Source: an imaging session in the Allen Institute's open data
# A motor cortex neuron that fired most after it had been paid

For eleven and a half minutes, one neuron in a mouse's motor cortex controlled the animal's water. When the cell fired, a spout moved toward the mouth. The mouse collected 51 rewards in 64 trials, which looks like mastery. Yet the neuron did not become more active, and its idle firing from before the task would have done at least as well. It produced most of its large signals once the water had arrived, when they could only delay the next trial.

The surrounding circuit was strongly engaged. At least a quarter of its cells switched on with licking, and their response grew as the task went on. And when single cells were made to fire with light, their usual effect was to quieten their neighbours. This session shows what a patch of cortex does when it is rewarded without, apparently, acquiring the skill.

## The circuit and the experiment

Layer 2/3 of motor cortex is a network of excitatory pyramidal cells, interconnected with each other and with local inhibitory cells. It combines sensory and frontal input and drives the deeper layers that send commands out of the cortex. A brain–computer interface makes one of its cells, the conditioned neuron, directly responsible for an outcome. In other mice on this task, that cell's activity rose about 2.2-fold within 40 trials, and local connections changed between days (Daie and colleagues, 2026, preprint).

Here the mouse was a ten-month-old female. Calcium signals, a proxy for firing, were followed in 450 other neurons of primary motor cortex, 170 µm deep. Cells with a history of expressing the glutamate transporter gene Slc17a6 carried the light-gated channel ChRmine and a calcium indicator. A second indicator had been delivered by a virus that does not select among neuron types, so some imaged cells may be inhibitory. Activity is given as a percentage change in fluorescence.

Each trial began with a sound. The conditioned neuron then had ten seconds to bring the spout within reach, in six or seven steps, and a lick released the water. After a reward, the next trial waited until the cell fell quiet. The gain, meaning spout speed per unit of activity, was cut twice during the task.

About a minute and a half of rest preceded the task. Before that, and again after the task, 50 presumed pyramidal cells, including the conditioned neuron, were stimulated one at a time while the other 49 were watched. All measurements below come from this one session. The mouse's earlier training is not known.

## The conditioned neuron answered reward with a second wave

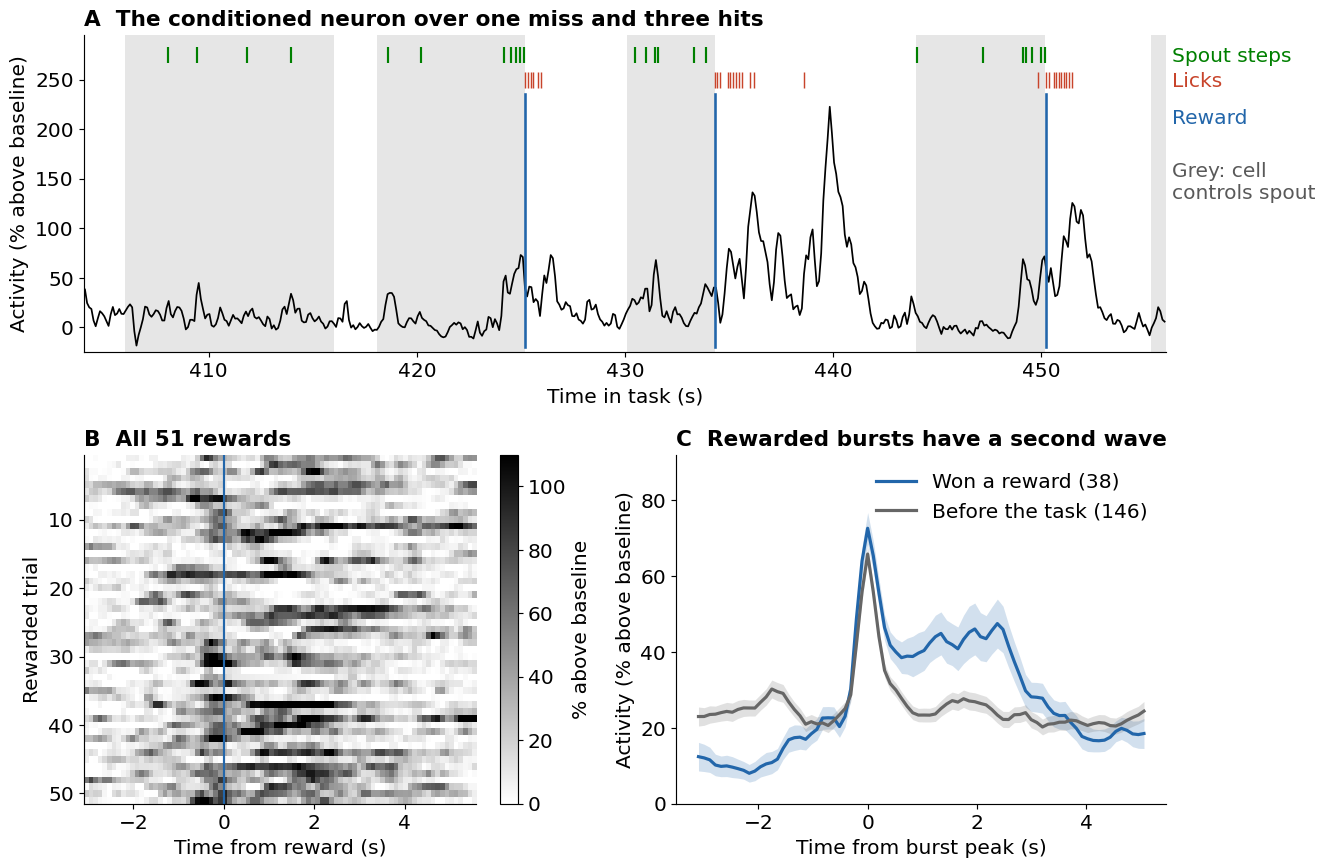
While it controlled the spout, the conditioned neuron averaged 12% above its baseline. In the three seconds after reward it averaged 35%. Those seconds made up 22% of the task but held 55% of the cell's strong activity, meaning moments more than 50% above baseline. The control periods made up 55% of the task and held only 23%.

About half of this contrast follows from the rules, because a burst ends the trial and its calcium lingers. The cell's idle activity, replayed under the same rules, averaged 13% during control and about 25% afterwards.

But the real signal had two peaks. It reached about 46% just before reward, dipped to 27% as licking began, and climbed back to 41% a second and a half later, when the lick bout was usually over. Bursts that won water were followed, one to three seconds later, by activity of 42%. Similar bursts before the task were followed by 25%, close to the cell's ordinary level (p ≈ 0.01). Calcium decay cannot fill that gap: when this cell was driven with light, its signal halved in about half a second.

The wave was uneven, lasting several seconds on some trials and missing on others. It was not private to this cell. Another 53 neurons (12%) were more active from 1.5 to 3 seconds after reward, although none rose as far relative to its own variability. Larger waves held up the next trial for longer, by as much as seven seconds. Waiting for the conditioned neuron to fall quiet took 91 seconds in all, 13% of the task, though idle firing alone would have cost 50 to 80 seconds.

Daie and colleagues also saw raised activity after reward and attributed it to lingering activity from the end of the trial. In this cell it looks more like fresh firing. My guess is that it is driven by something that follows drinking, such as swallowing or a shift of posture. A reward signal proper would look much the same.

## The cell did not fire more when the task got harder

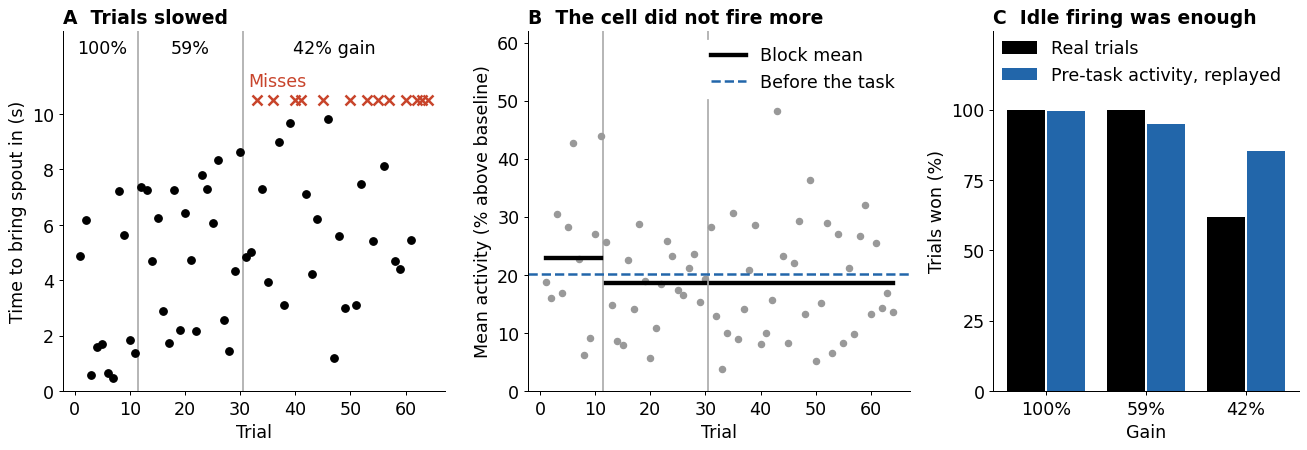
The gain fell to 59% of its starting value at trial 12 and to 42% at trial 31. The conditioned neuron did not compensate. Its activity while controlling the spout was about 12% in all three blocks. Averaged over whole trials it was 23%, 19% and 19%, against 20% during the stimulation period before the task, leaving out its own light-driven responses.

Performance therefore followed the gain. The median control period lengthened from 1.7 to 6.1 to 7.8 seconds. The mouse won all of the first 30 trials and 21 of the last 34 (62%).

Idle firing was enough to match or beat this record. A simple model of the spout, fitted to the task, reproduced the outcome of 63 of the 64 trials. Fed the cell's activity from before the task, it won 99%, 95% and 85% of trials at the three gains. The short rest period gave nearly the same figures.

The late misses need not mean that the mouse gave up. Baseline fluorescence sank by about 6% in the last block, in this cell and across the field, partly through instrument drift. Because the threshold for moving the spout was fixed, the cell had further to climb. Restoring the baseline in the model rescued 6 of the 13 misses.

One result points toward learning. Activity in the last second before reward grew from about 30% in the first two blocks to 41% in the third, a steeper trend than in 95% of the other cells. However, a lower gain and a sunken baseline let only bigger bursts win. The cell's early activity, replayed at the lowest gain with no learning at all, gave about 35% from the early baseline and 45% from the late one.

Perhaps a spontaneously busy cell left little to learn at first, and the hard block, at six and a half minutes, was too short. What most clearly set the task apart from idle firing was the wave that followed reward.

## Licking recruited at least a quarter of the population

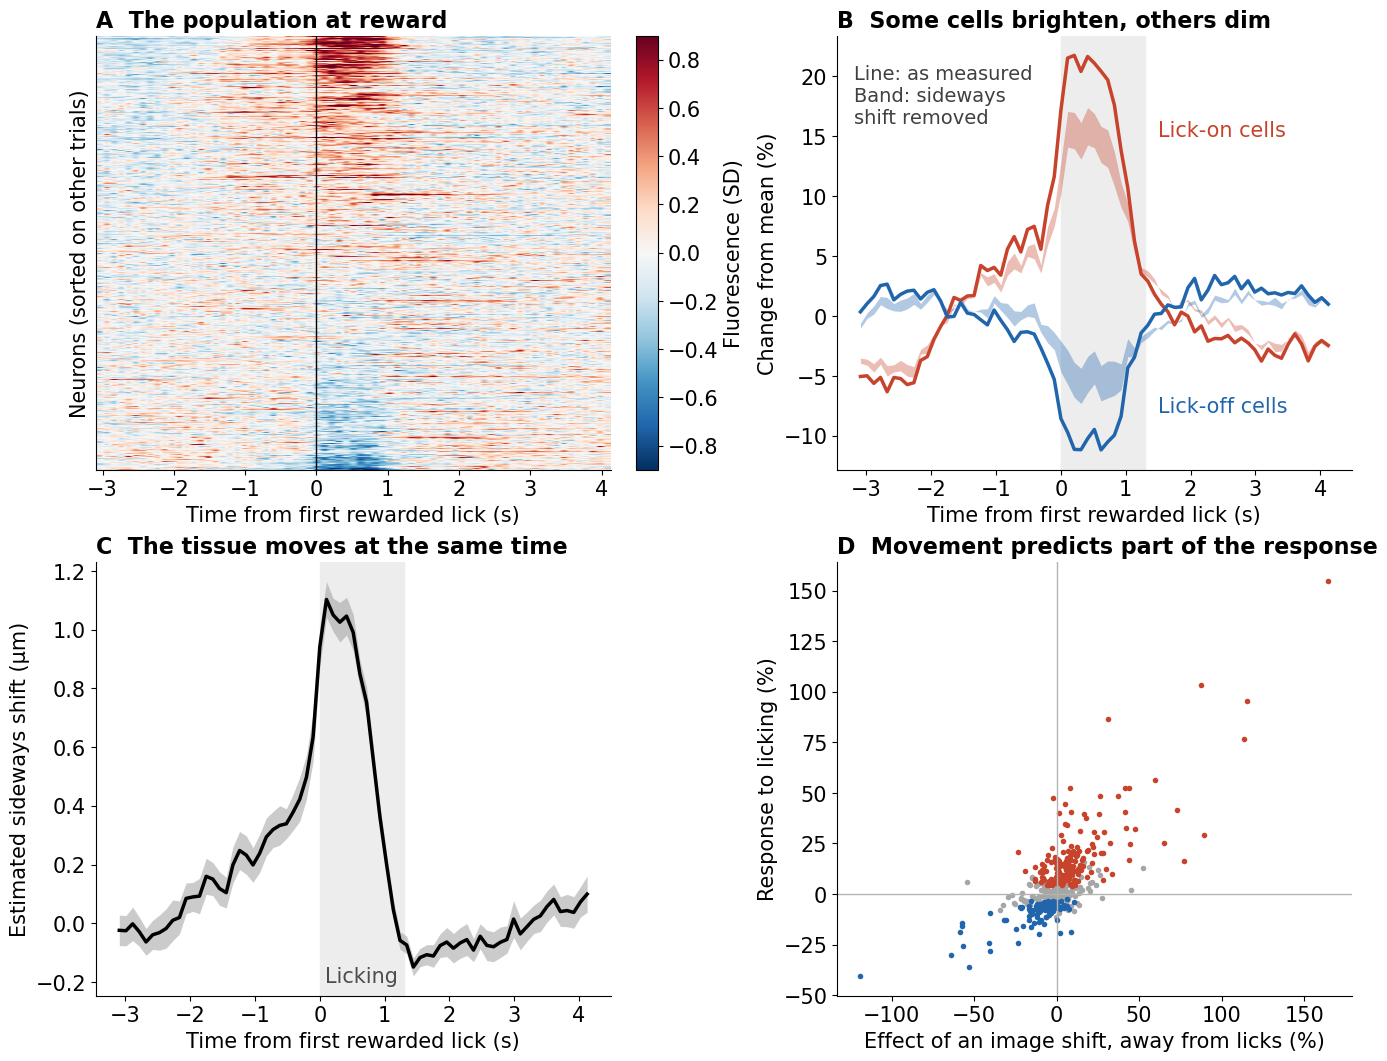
The start of a trial meant little to most neurons. Only 13 of the 450 (3%) responded to it detectably, where chance would give about 1%. Drinking had a far wider effect. In the first second of rewarded licking, 157 cells (35%) brightened and 89 (20%) dimmed. The typical lick-on cell rose by 14% and the typical lick-off cell fell by 7%. Responses on odd and even trials correlated at 0.87, and both groups had largely recovered by the end of the 1.3-second bout.

Not all of this was firing. Licking shifted the brain sideways by about a micrometre, with much the same time course, and so small a shift can brighten one cell and dim another. A cell's sensitivity to image shifts, measured away from licking, predicted its lick response with a correlation of 0.7. Sideways movement accounted for a fifth to a third of the lick-on signal and one to two thirds of the lick-off dip. Allowing for it left at least 115 lick-on cells, a quarter of the population, and 35 to 60 lick-off cells.

The remaining lick-on signal behaved like calcium, lagging the movement by one or two tenths of a second and outlasting it. The lick-off cells are less certain. Their dimming followed the movement without a lag, and movement in depth was not measured. Among the 50 stimulation targets, whose generous outlines made them less sensitive to shifts, 15 brightened and only three dimmed.

The response seems tied more to the action than to the water. Thirty-four brief, unrewarded lick bouts evoked a weaker version of the same pattern (correlation 0.68, or about 0.5 allowing for movement). The lick-on group began to rise about two seconds before reward, but so did the tissue shift. The mouse was probably already moving, perhaps with licks that fell short of the spout.

The two groups were intermingled. A cell's response hardly predicted that of its nearest neighbour, and cells 400 µm apart were almost as correlated as adjacent ones. The conditioned neuron was only loosely attached to the lick-on group, correlating with it at 0.31. The whole population predicted only 19% of its variance on held-out stretches.

A plausible mechanism is a movement-related input that excites a scattered set of cells. Local interneurons may then suppress a smaller set.

## The licking response grew, but single outcomes left little trace

While the conditioned neuron's average held steady, the population's response to drinking strengthened. From the first 17 rewards to the last 17, the lick-on group's mean response grew from 14% to 24% (p ≈ 0.001). The tissue shift also grew, by roughly a third, and could explain why the lick-off dip deepened from 8% to 11%. It did not explain the lick-on growth. With sideways movement removed, that response still nearly doubled.

The mouse was not simply licking faster: it made 7.9 licks in the first second early on and 7.8 late. The growing shift suggests that it was moving more forcefully. Rewards fell from 6.8 to 3.2 per minute over the same period, so one guess is that scarcer water drew a more vigorous response. Time, gain and reward rate changed together, and this session cannot separate them.

From one trial to the next, little carried over. In the hard block, neither the conditioned neuron nor the lick-on group began a trial detectably differently after a hit than after a miss. The mouse won 12 of 22 trials after hits and 9 of 12 after misses, too few to establish a difference. A large second wave did not predict a faster next trial.

## At rest, the two groups were not opponents

During the task, the average signals of the lick-on and lick-off groups correlated at −0.61. At rest they correlated at +0.41.

Much of this reversal was mechanical. The tissue moved three to four times as much in the task as at rest, and allowing for sideways shifts weakened the task correlation to between −0.4 and zero. Nor did the two groups have any special bond at rest. Randomly drawn groups of the same size correlated at about 0.6, because averaging many cells brings out a faint signal that they share. Individual lick-on and lick-off cells correlated at only 0.01.

The finer structure did differ between the two states. The pattern of correlations among cell pairs at rest matched the task pattern at only 0.26. Equally short stretches of the task matched the remainder at 0.61 to 0.71, and most of that gap survived allowing for sideways movement.

The lick-on group burst nine times a minute during the task, a third of the time with no recorded lick, and twice in the whole rest period. The larger resting burst coincided with a shift of the tissue and was probably a spontaneous movement.

These cells therefore show no sign of a fixed rivalry. Probably they share a weak common drive in quiet wakefulness, which movement-related input overrides when the animal acts. The rest period was brief and had no behavioural record, so this reading is tentative.

## One firing cell quietened its neighbourhood

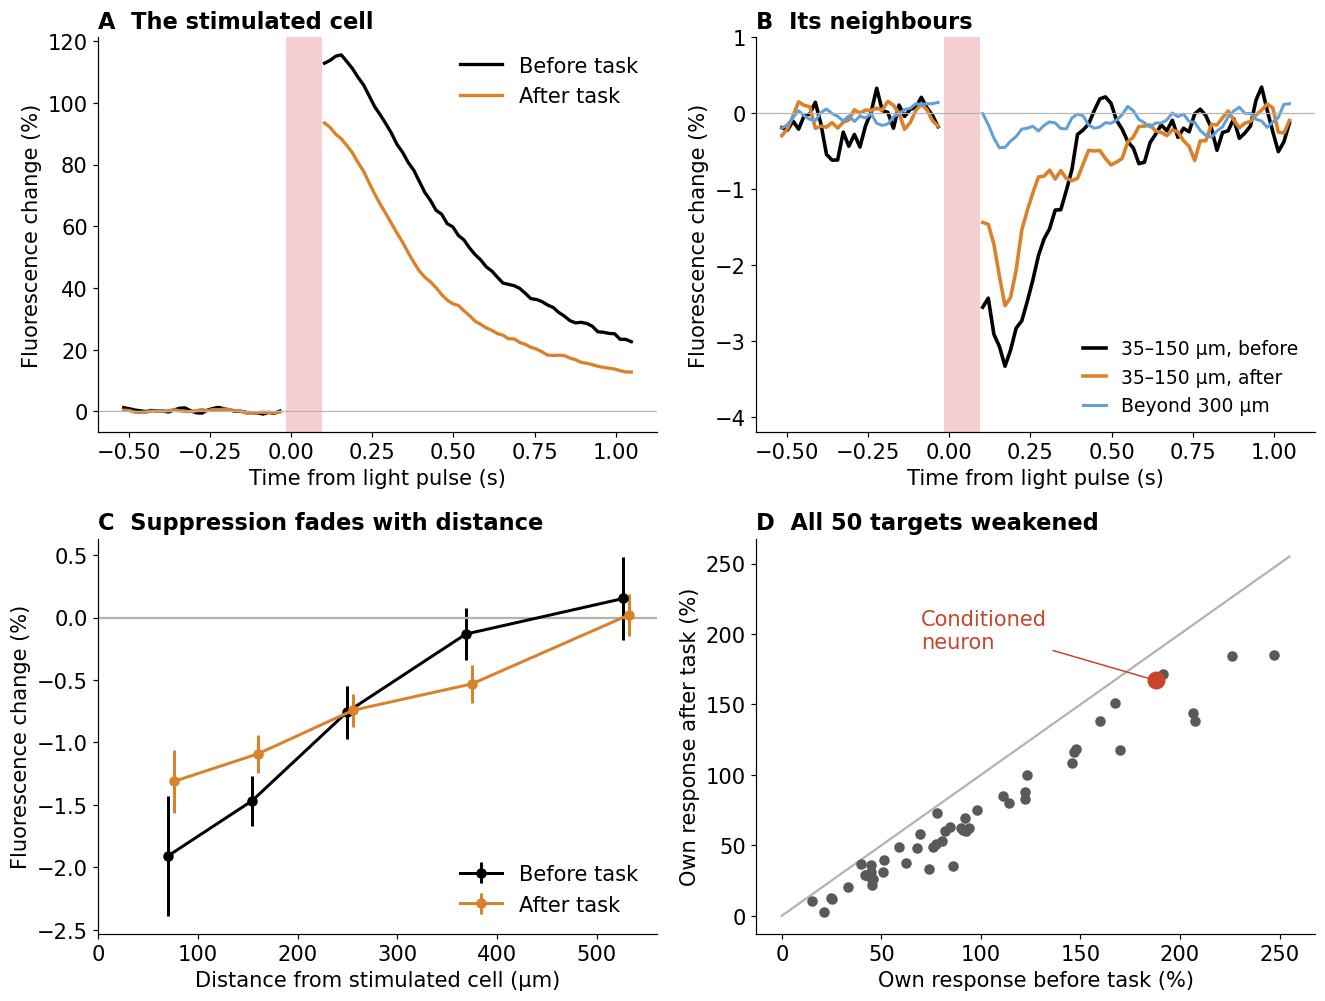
A light pulse lasting under a tenth of a second drove every one of the 50 targets before the task. The median target brightened by 85% over the following third of a second.

Its neighbours dimmed. Cells 35 to 150 µm away fell by 1.9% on average, reaching a trough of 3.3% about 170 ms after the pulse began. They had mostly recovered by half a second. The suppression was less than half as strong at 200 to 300 µm and was absent beyond 450 µm. All distances rest on an image scale judged from the size of cell bodies; the scale on record would double them.

The effect was small but general. Near cells were suppressed more than distant ones for 41 of the 49 usable targets before the task and 37 afterwards. In both periods the difference exceeded all of 1,000 shuffles of target identity. Cells with the most ongoing activity were suppressed most, as expected if inhibition removes spikes that would otherwise have occurred. A detector recovering from the flash is an unlikely cause, because the dip depended on distance from the target and did not track the amount of stray light.

Strong excitation was rare, and responses below about 10% would have been missed. Among about 2,400 directed pairs, only three showed it both before and after the task. One pair was 27 µm apart, close enough for the light to reach both cells. The other two, about 120 and 160 µm apart, are candidates for strong connections. Cells that fluctuated together in the task showed little or no extra influence on each other.

Suppression by single neurons is known from visual cortex (Chettih and Harvey, 2019), and models require strong connections from excitatory to inhibitory cells to produce it (Sadeh and Clopath, 2020). Stimulating ten motor cortex cells at once gives excitation within about 60 µm and often inhibition beyond (Daie and colleagues). The probable route here is from the target to nearby interneurons, and from them to many surrounding cells.

One observation does not fit neatly: targets with larger responses did not produce reliably stronger suppression. Calcium amplitude may be a poor guide to spike count across cells. The light may also have recruited unseen cells, since only the 50 targets were watched and the stimulation log, unlike the experimenter's notes, lists four cells per pulse.

## The task left no detectable mark on the conditioned neuron's connections

After the task, all 50 targets responded less to light, keeping a median of 70% of their earlier response. The extra suppression of near over distant cells seemed to shrink in proportion, by about a third. The conditioned neuron kept 89% of its response, among the best figures. That is less special than it sounds, since the other strongly driven cells kept 67% to 90%.

Its place in the network looked unchanged. Stimulating the other cells moved it by less than half a percent on average, both before and after. Stimulating it lowered them by about half a percent or less in both periods. This is a coarse test: only a change of about two percentage points, as large as the whole effect on near neighbours, would have shown.

The general weakening probably reflects the method. Responses ran down by 15% to 20% within each stimulation period. The second period began nearly where the first had left off and lasted three times as long. This was a slow process: a cell stimulated again after only two or three seconds gave at least 95% of its usual response. Prolonged imaging is known to desensitise another light-gated channel (Russell and colleagues, 2026). Something similar may have happened here, although a change in the animal's state could also contribute.

## What this session suggests

Fifty-one rewards did not measurably raise the conditioned neuron's activity or alter its average coupling to its neighbours. One short session says nothing against the learning seen in other mice. It does show that a high success rate can come from a cell's existing habits.

It also suggests a difficulty for any learning rule. This neuron fired most after the outcome, more than a hundred other cells became active at the moment of reward, and the neuron's own firing had almost no detectable excitatory effect on the cells tested. My guess is that under these conditions, with most rewards arriving anyway, the circuit had little evidence about which cell was earning the water.

